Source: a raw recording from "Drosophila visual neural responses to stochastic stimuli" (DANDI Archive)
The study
The authors alter ion channel expression in single cell types of the fruit fly motion-detection circuit and ask how the timing of excitatory and inhibitory inputs relates to speed tuning. T4 (light edges) and T5 (dark edges) are its direction-selective cells.

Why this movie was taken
It is one of many recordings comparing manipulated flies with controls. By its label (T4T5_GC6f_CacRNAi), this living female is a genetic control: a cacophony (calcium channel) RNAi transgene with no target cell type. Two-photon imaging (930 nm) of T4 and T5 in the optic lobe with GCaMP6f, brighter as calcium rises. Left: fluorescence, fixed contrast. Right: dF/F against each pixel's 25th percentile in this clip, -26.7% (black) to +258% (white), dim pixels damped. 195 frames, 0 to 59.69 s, about 0.31 s apart, each averaging 4 raw frames; only the first 780 of 12762 raw frames. Times assume 13 Hz (the series header says 3 Hz, taken to be an error). Visual stimuli were used in the session, but what was shown here is not stored. Horizontal stripes or uniform flicker are probably stray stimulus light. Stored frames appear already motion-corrected, so black margins and jumps can occur; bleaching is uncorrected. Scale not recorded; view may be rotated or mirrored. The clip was not chosen for its content.

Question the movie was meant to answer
Does calcium in T4 and T5 neurons of this control fly change during the session, and if so, where and when?

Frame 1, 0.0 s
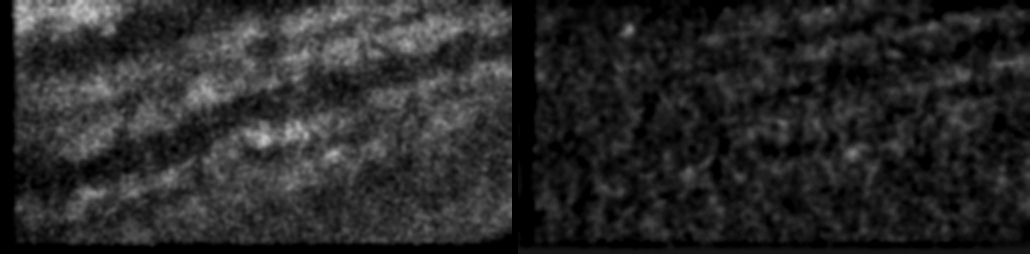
T4 and T5 neurons compute the direction of motion in the fly's optic lobe. From other work, T4 dendrites in medulla layer 10 compare inputs signalling light edges, and T5 dendrites in the first lobula layer do so for dark edges. Both send axons to the lobula plate, where four stacked layers each collect terminals tuned to one of four directions. Motion in a cell's preferred direction depolarizes it and opens voltage-gated calcium channels, and GCaMP6f brightens. The cacophony RNAi would deplete the main presynaptic calcium channel, but with no target cell type here, transmission onto T4 and T5 should be intact. The experiment asks whether, where and when these neurons respond.

The GCaMP-filled processes form oblique, roughly parallel bands separated by a darker gap, as expected of layered neuropil; these are probably lobula plate terminal layers, though one frame cannot assign layers or separate T4 from T5. A few brighter clumps along the bands may be dense terminals or higher resting calcium. The neurons appear near baseline: dF/F is low and grainy, with only faint elevation along some bands and a few small spots. The close-up shows no convincing active terminal, so nothing yet reveals a coordinated visual response.

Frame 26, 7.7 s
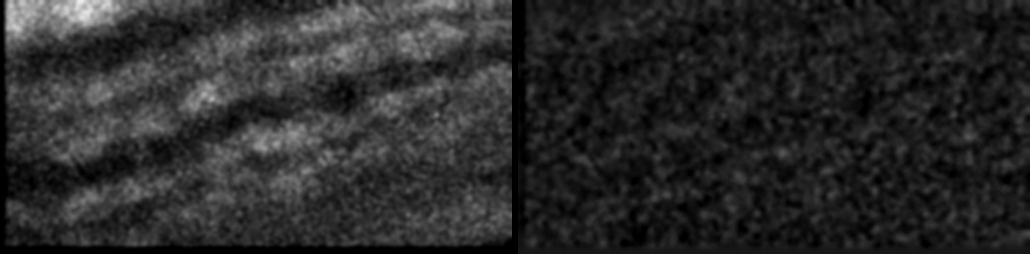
T4 and T5 settle to resting calcium within about 1.5 s and stay there. By 0.3-0.6 s the faint elevation at 0.0 s has become a real rise of about 20-50% in the resting clump and in bands toward one end of the neuropil, while the opposite end stays at rest. It is mostly gone by 1.2 s. Displacement or a change in laser power should not spare one end while lifting the other, so this was probably calcium decaying after a brief drive. A response to the recording or stimulus switching on, or the tail of earlier motion, are guesses.

From then to 7.7 s no band or terminal brightens and holds above the noise. The clumps keep their place and brightness, which favours dense processes or steady resting calcium there.

In other work, T4 and T5 respond strongly to motion in the preferred direction and hardly at all to the opposite direction (PMC5582866). Quiet terminals would therefore fit a static screen, or motion in other directions or outside these receptive fields. They do not suggest weakened transmission.

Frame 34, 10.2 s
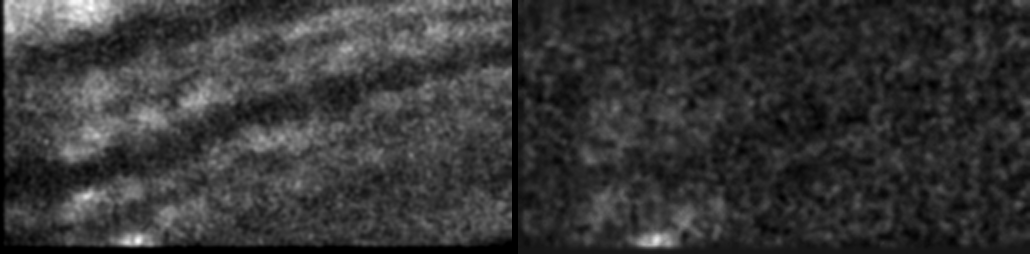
T4 and T5 now give their first strong response: calcium rises in processes at one end of the bands, while the rest of the neuropil stays near baseline. A patch in the band below the dark gap brightens between 8.0 and 8.6 s. By 8.9 s the facing end of the band above the gap and a spot at the field margin have joined it, and by 9.2-9.8 s the signal covers several neighbouring patches. At 10.2 s it is more diffuse, with the marginal spot still strongest. The bands hold their position, so calcium entry explains this better than tissue movement.

The lobula plate map is retinotopic, so this confinement probably means that motion reached only one part of visual space. If the bands are different layers, their near-joint activation suggests more than one motion direction, or brief steps within one stimulus. A light offset that adds equally to dark and bright tissue starts climbing at the same time. It is not calcium but probably stray light from a brightening screen, so visual drive is likelier than spontaneous activity.

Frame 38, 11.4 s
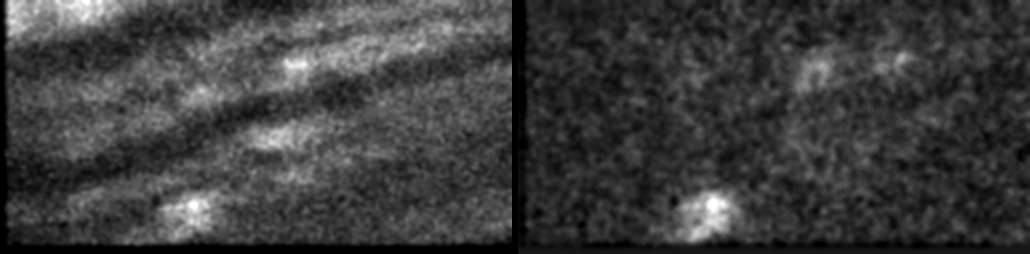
Calcium activity in the T4/T5 processes moves along the neuropil instead of simply fading. The patches that led the first response weaken from about 10.5 s and are back at baseline by 11.4 s. Meanwhile, processes farther along the lowest band brighten: a faint streak at 10.5 s becomes discrete spots at 10.8 s, probably single terminals or small clusters, then a strong merged patch by 11.4 s as the original marginal spot fades. That continuity makes the marginal spot credible as activity.

At 11.4 s two patches also rise clearly in the band above the gap, farther along in the same direction. Both already have weak precursors at 11.1 s, so they are probably real responses.

Successive activation fits an edge crossing neighbouring receptive fields in a retinotopic map, each group calming after it passes. Separate local stimuli in sequence could look the same. Voltage-gated calcium entry probably drives each rise, but the frames cannot identify the channel, layer or cell type.

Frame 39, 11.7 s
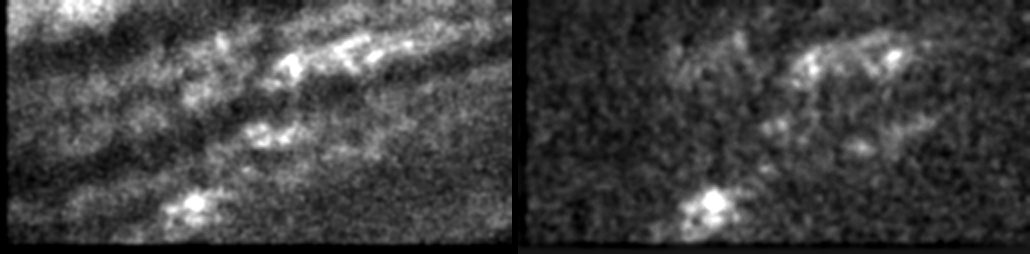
T4/T5 calcium activity now spreads to several bands at once. In the band above the gap, the two patches that rose at 11.4 s have brightened sharply in the same places, and the stretch between them has risen too. Weaker rises appear in a neighbouring process farther out and in small spots in the band below the gap. The lowest-band patch stays strong in place, so its terminals are still active or their calcium has not yet cleared.

Recruiting a whole stretch within about 0.3 s fits voltage-gated calcium entry into many terminals together. It weakens my picture of one narrow edge stepping between receptive fields: a longer edge, or motion over a wider area, now seems likelier. Activity in separate bands could mean several direction-tuned layers are engaged, but that is a guess. The sharper image in this frame could exaggerate the faintest spots, though not the main rise.

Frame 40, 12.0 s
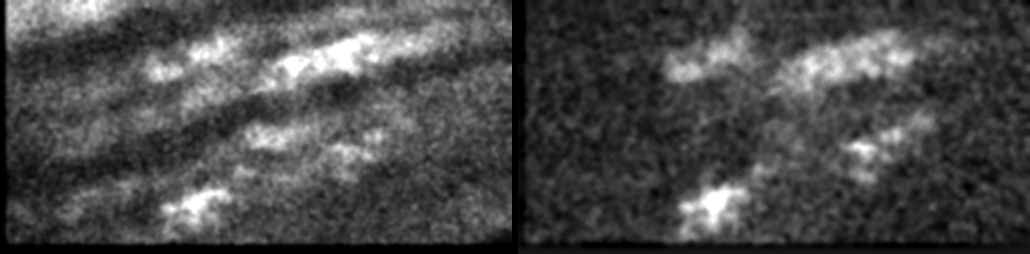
Recruitment of T4/T5 processes is still growing, and within each band neighbouring terminals now rise together. In the band above the gap, calcium fills in between the earlier hotspots to form one nearly continuous active stretch. The process farther out, only modestly raised at 11.7 s, now responds strongly, and the more distant spots in the band below the gap strengthen and join into a streak. The lowest patch stays high and extends slightly along its band. The diffuse stray light has also grown, but it lifts the whole field evenly by far less than these sites rise, so it cannot account for them.

Growth at already active sites supports continuing visual drive, probably motion over a wider area, though GCaMP6f's own rise time could add to it. The resting clump is about 50% above its resting level, up from almost nothing at 11.1 s. That modest rise on a high baseline suggests that dense processes there include some responding terminals.

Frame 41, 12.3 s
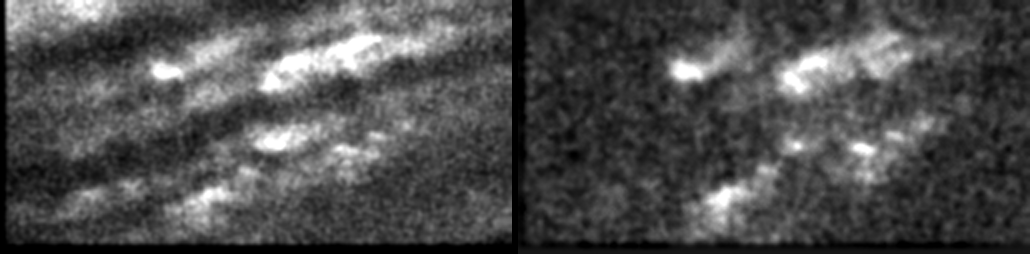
T4/T5 activity is now being redistributed within the bands instead of simply growing. In the band above the gap, calcium rises further at the near end of the active stretch while the far part stops growing. In the outer process the tip brightens sharply and the rest weakens a little. The lowest patch shrinks and dims, yet a weak trail extends from it along the band to the resting clump, which climbs to about 80% above rest. That supports responsive terminals within the clump, beyond its dense resting signal.

Fresh rises beside declining neighbours suggest that drive is passing between groups of terminals, with calcium clearing from those no longer excited. The leading activity shifts one way above the gap and the opposite way below it, which a single edge crossing a shared retinotopic map would not readily produce. Several moving features, or different response delays among cells, are likelier guesses.

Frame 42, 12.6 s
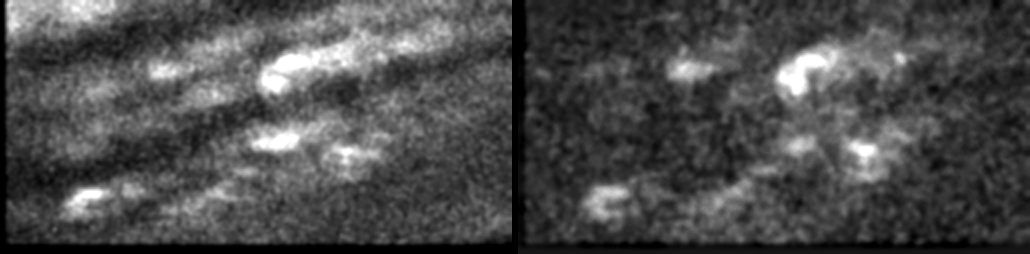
T4/T5 activity keeps passing between groups of terminals, with some switching off as others switch on. The lowest patch loses about half its signal within about 0.3 s, near GCaMP6f's own decay, so its excitation has probably ended and calcium is being cleared. Over the same interval, a group at the end of the band below the gap climbs from about 20% to 120% above rest. It is the group that led this response at 8.6 s and had returned to baseline by 11.4 s. Its second rise in one episode is therefore renewed drive to the same cells rather than calcium spreading from the lowest patch.

Above the gap, activity contracts to the near end of the stretch, where terminals stay high while those farther along decline. The outer tip fades too. Below the gap, one farther spot strengthens slightly.

A group that fires twice several seconds apart does not fit one edge passing once. A second moving feature, a reversal, or cells with different delays sharing that spot are plausible guesses.

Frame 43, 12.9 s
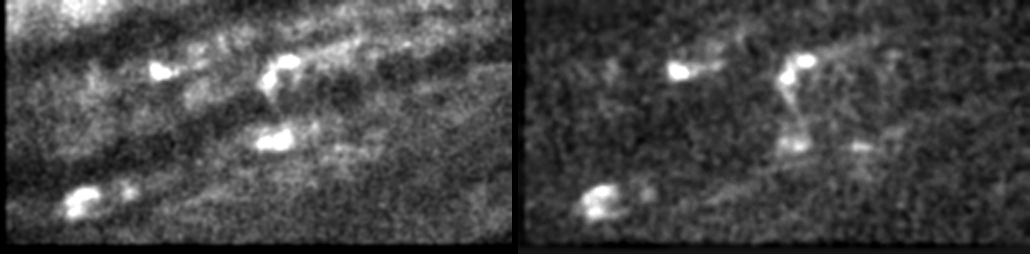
T4/T5 activity is narrowing to a few groups of terminals. The group that began this response climbs further in place, to nearly 200% above rest and about twice its first peak, so those cells are being driven again and more strongly. The tip of the outer process above the gap, which had been fading, brightens again, suggesting renewed input rather than simple decay.

Elsewhere calcium is clearing. Above the gap, the active stretch shrinks to two compact spots at its near end and the diffuse signal beyond them falls away. Below the gap, the farther spot that had just strengthened loses about half its signal, while the resting clump keeps its elevation. A slightly sharper, shifted image may exaggerate the compactness, but not this mix of rises and falls.

A faint strand now runs from the near-end spots across the gap toward the clump. It could be an axon crossing between layers, but one weak frame cannot show that.

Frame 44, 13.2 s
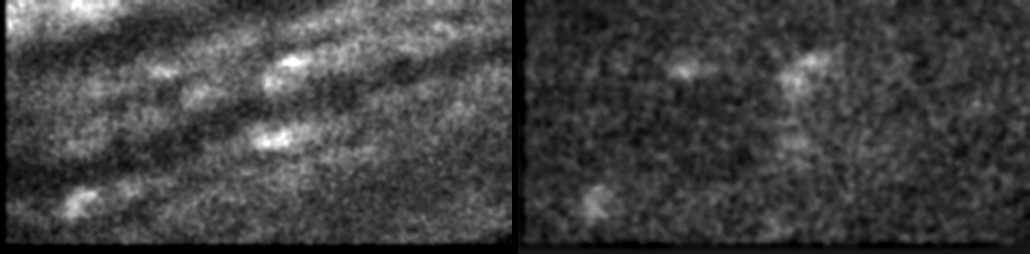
T4/T5 activity falls almost everywhere at once, ending the phase in which some terminals switched on as others switched off. The tip of the outer process, the group at the end of the lower band and the farther spot below the gap each lose half or more of their signal within about 0.3 s. The near-end spots above the gap and the resting clump fall less, and no new group takes over. The slightly softer image may exaggerate the fall, but blur alone would not remove so much signal.

A shared drop across separate bands suggests that their drive ended together. Stray light has just stopped climbing, so the likeliest reason is that the screen stopped changing, though motion leaving these receptive fields would look similar. The speed fits voltage-gated calcium entry shutting off while calcium is cleared and GCaMP6f unbinds it. Residues at the same sites are probably its tail.

The resting clump is still about 50% above rest, so it combines a high baseline with a slower-clearing response. The strand across the gap is too faint to confirm as an axon.

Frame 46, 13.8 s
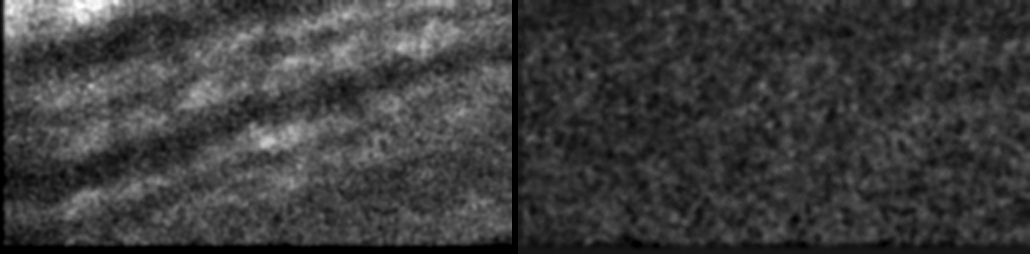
T4 and T5 terminals clear most of their calcium, closing a response episode that began at about 8.3 s. By 13.5 s the group at the end of the lower band is down to about 30% above rest and the near-end spots and outer tip to under 50%. By 13.8 s only traces of roughly 10-25% remain at these sites. With no fresh rise anywhere, these are most likely a decaying tail, set by calcium extrusion and buffering together with GCaMP6f's own unbinding.

The bands remain visible in raw fluorescence, so the signal was lost through falling calcium, not loss of the tissue from focus. The resting clump dims but is still the brightest part of its band, consistent with a high baseline plus a modest response.

Stray light stays at its raised level while calcium falls. These cells therefore seem to have followed the change in the scene and not its brightness, as expected of motion detectors. A screen that has become bright and static is a reasonable guess.

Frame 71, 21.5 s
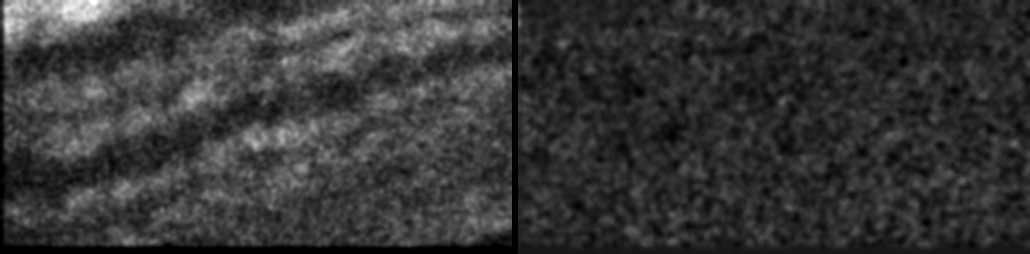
T4 and T5 terminals rest for almost all of these 7.7 s. After the last tail clears, no band or local group rises and holds above the noise, including the sites that led or ended the first response. A brief thin rise at the tissue margin near 17.8-19.1 s fits residual displacement there better than calcium entry. The bands remain visible, so the silence is physiological, though a very brief event could be missed.

Stray light stays high and steady until about 21 s, then begins to fall at the end of this interval. Terminals that stay silent under lasting brightness were probably driven earlier by moving contrast, not by light level. They neither rebound nor fire a second volley, so the earlier episode probably depended on external drive rather than on self-sustaining activity. A bright, static scene would fit this pause, though motion in non-preferred directions or elsewhere in visual space would look the same.

The resting clump stands out less from its band, without a clear dF/F change; added stray light and slight focus drift are likelier than lower resting calcium.

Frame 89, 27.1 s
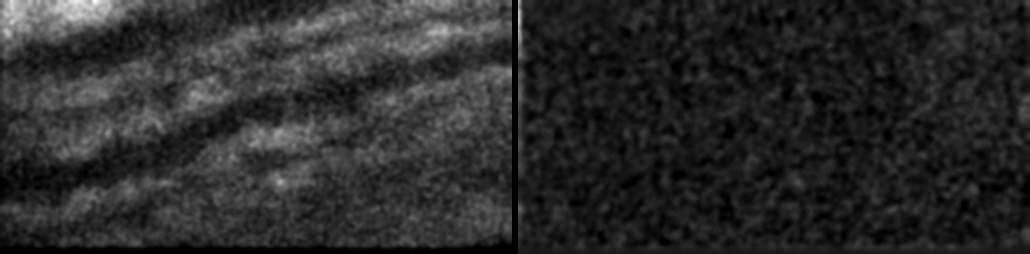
T4 and T5 give a second, smaller response after about 10 s of rest, as the stray light completes its fall. A weak, diffuse rise of about 20% appears first, at 24.9-25.2 s, above the gap near the end where the first response began. From 25.5 s calcium rises at the opposite end of the bands, on both sides of the gap. By 26.5 s several patches there are 50-90% above rest and bright in raw fluorescence. By 27.1 s they have nearly cleared.

Several patches rising over about 1 s while the bands hold their position cannot readily be noise or displacement, so this was probably visually driven calcium entry. The screen was darkening, which suggests dark edges and therefore T5, but the cell type is a guess. Activity at one end before the other would fit an edge crossing much of the retinotopic map, with most cells between them tuned to other directions or contrasts.

A small spot below the resting clump at 27.1 s has hardly any dF/F rise, so a slight focus change is likelier there than activity.

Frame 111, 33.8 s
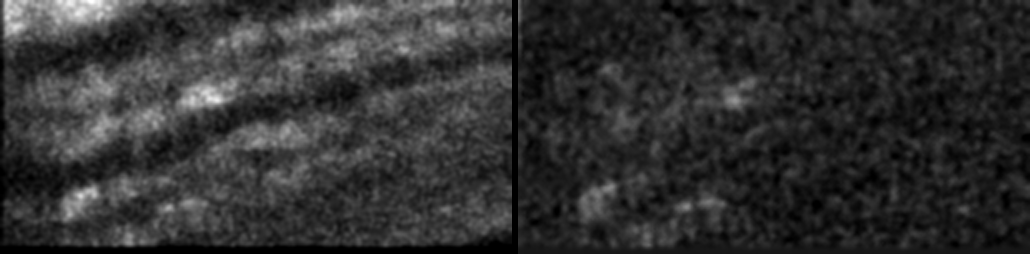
T4 and T5 terminals begin a third response, about 6 s after the last one cleared and just as stray light starts to climb again. All bands are near baseline through 32.6 s. Faint rises appear at 33.2-33.5 s, and by 33.8 s calcium is up at several separate sites: a compact group at one end of the band below the dark gap, a short streak farther along and lower, a spot at the nearby tissue edge, and a patch in the band above the gap. Weaker, diffuse signal surrounds the upper patch's end of that band. The main sites also brighten in raw fluorescence while the bands hold position, so calcium entry is likelier than displacement.

The compact group is the same one that led the first response, and it again responds as the screen brightens, about 25 s later. This suggests the same part of visual space was driven by moving light edges, which would favour T4, though that remains a guess. Rises on both sides of the gap suggest a shared visual drive. The resting clump has not joined.

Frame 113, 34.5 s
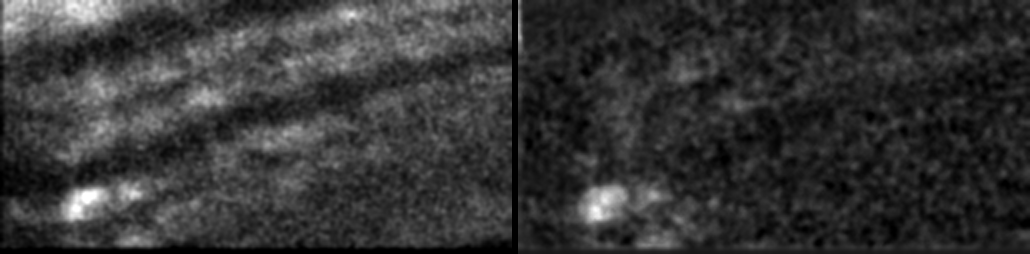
The third T4/T5 response now concentrates in one group of terminals instead of growing at every site. The compact group at the end of the band below the gap climbs from about 65% above rest at 33.8 s to 110% at 34.2 s and 200% at 34.5 s, resolving into two bright hotspots, and its next neighbour along the band joins. The hotspots are probably separate terminals or small clusters. A climb this steep and sustained fits strong depolarization opening voltage-gated calcium channels, on top of GCaMP6f's own rise time.

Elsewhere drive is briefer or weaker. The short lower streak fades into diffuse signal, and the patch above the gap declines steadily from its peak at 33.8 s, while the outer process above it rises modestly. The tissue-edge spot dips and returns, which small displacements there could explain.

Strong activity at this end of the bands again suggests that the same part of visual space was stimulated. The unequal time courses weaken my idea of one drive shared across the gap.

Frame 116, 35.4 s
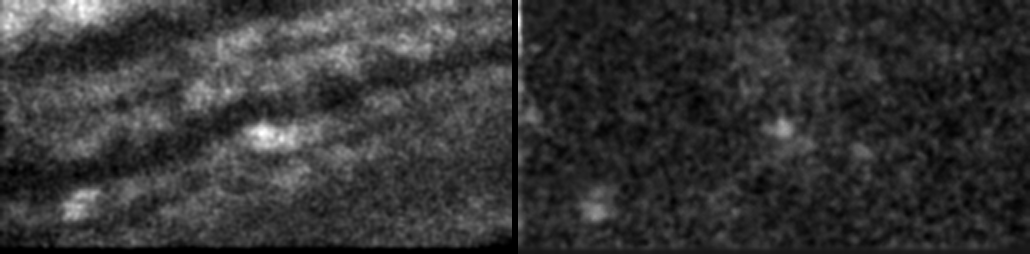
The leading T4/T5 group reaches its peak and then shuts down, while a different group farther along begins to respond. The two hotspots at the end of the band below the gap merge into one intense patch at 34.8 s, about 260% above rest, stay strong at 35.1 s, then drop to roughly a third of their peak by 35.4 s. Excitation had probably ended by about 35.1 s, letting extrusion and buffering clear calcium at close to GCaMP6f's own decay speed. The neighbour along the band fades sooner, by 35.1 s, so these terminals were not driven equally long.

At 35.4 s the resting clump joins, brightening in both fluorescence and dF/F, with a weaker spot beyond it and a faint, diffuse rise above the gap. With almost nothing active between the two groups at 35.1 s, this looks like recruitment of separate cells rather than calcium spreading. Stray light is still rising, so a stimulus reaching another part of visual space is a reasonable guess.

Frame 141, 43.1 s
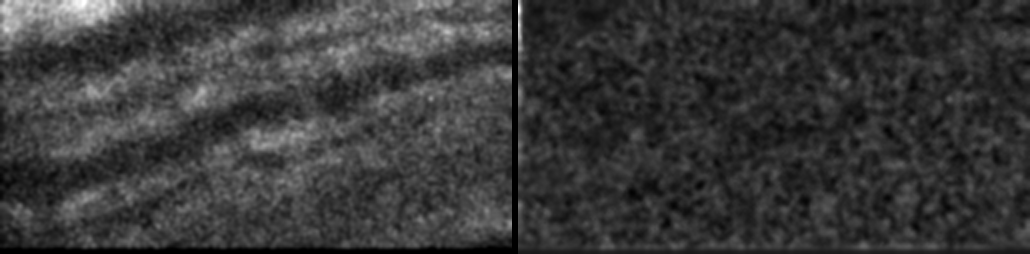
T4 and T5 activity first moves on along the neuropil, then returns to rest. At 35.7 s the clump is already declining, while the spot beyond it and diffuse signal above the gap strengthen. The far spot peaks near 36.0 s, about 85% above rest, then fades by 36.6-36.9 s. The group that led this response is at baseline by 36.0 s. Activity has therefore passed from one end of the bands through the clump to cells beyond it, in the same overall direction as the early part of the first response. This again fits an edge crossing a retinotopic map. The episode lasted about 3.5 s, against about 5.5 s for the first.

From about 37 s to 43.1 s no group rises and holds above the noise. Stray light keeps climbing until about 38 s and then stays high, so a little of the brightening passes without visible calcium here, and steady brightness again evokes none. Quiet after each episode favours external drive, probably motion, over self-sustaining activity; the different lengths and sites suggest that the stimuli were not identical or reached different cells.

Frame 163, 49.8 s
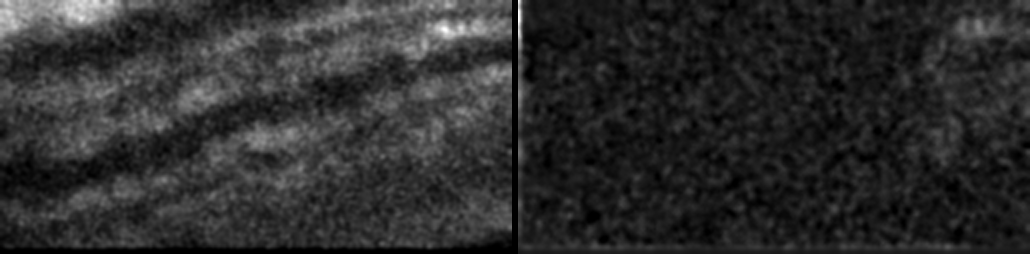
T4 and T5 terminals respond again as stray light falls for the second time. They rest through about 46.5 s. At 46.8-47.4 s a weak, diffuse rise of about 20-25% appears above the gap near the end where the brightening responses begin. At 48.9 s calcium rises at the opposite edge of the neuropil, to about 55%. By 49.8 s a short row of adjacent patches in the band above the gap has joined it, about 70% above rest and bright in raw fluorescence, with a weaker diffuse rise across the gap. The bands nearly hold position, so calcium entry is likelier than displacement.

This repeats the response near 25-27 s: the same sites, the same order of ends and the same phase of the light cycle. Darkening makes T5 driven by dark edges a plausible source, but the movie cannot confirm it. Most of the neuropil between, including the resting clump, stays quiet, as expected if the edge is preferred by few of these cells. The recurrence after about 24 s supports a repeating stimulus.

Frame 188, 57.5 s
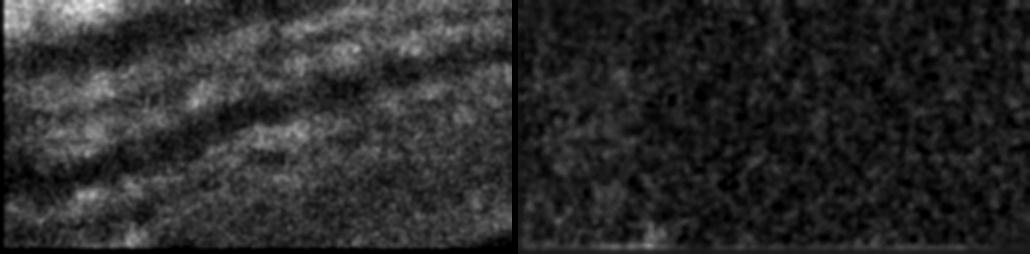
This T4/T5 response ends quickly, after passing from one small group of terminals to its neighbours. The row of patches above the dark gap fades by 50.5 s. At 50.8-51.1 s a compact spot right beside it rises to about 85% above rest, also in raw fluorescence, and part of the row revives, so separate terminals probably took the lead. The diffuse signal across the gap returns at 50.8 s and is gone by 51.1 s. By about 51.7-52 s everything is near the noise, as expected once calcium entry stops and extrusion takes over. Stray light reaches its floor at about the same time, so drive probably ended with the darkening. Activity at this end lasted about 3 s and stayed local.

All bands then rest through about 57 s. At 57.2 s the group that led both responses to brightening shows a brief rise. At 57.5 s a small spot brightens at the tissue margin near it, with very faint, diffuse elevation across nearby bands, as stray light starts to climb. Its appearance in raw fluorescence suggests a new response starting, though image displacement at that margin could contribute.

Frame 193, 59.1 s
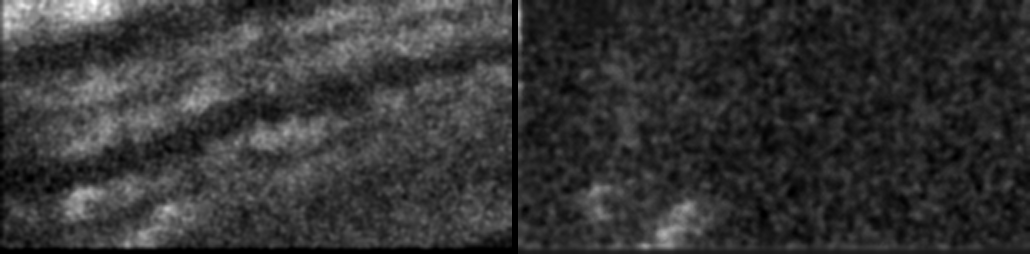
T4 and T5 terminals are now clearly responding to a third brightening. The marginal spot that appeared at 57.5 s extends inward from about 57.8 s along an oblique process, and by 59.1 s it is an elongated active patch, bright in fluorescence as well as dF/F. Displacement at the edge could not easily make that. Its marginal part peaks at 58.8 s and has halved by 59.1 s while the inner part is still rising, so activity is already moving inward.

A second group, at the end of the band below the dark gap, builds up more gradually from about 57.8 s to roughly 60% above rest at 59.1 s. It is the site that led the two earlier responses to rising light. The build-up over about 1 s is slower and weaker than at 33.5-34.8 s, suggesting slower or weaker depolarization. Only faint signal appears above the gap, and the resting clump stays quiet.

Responses near 8.3, 33 and 57.5 s each begin as stray light starts to climb, about 24-25 s apart, and share this end of the bands. A stimulus cycle of about 25 s, driving the same cells each time, is the simplest explanation.

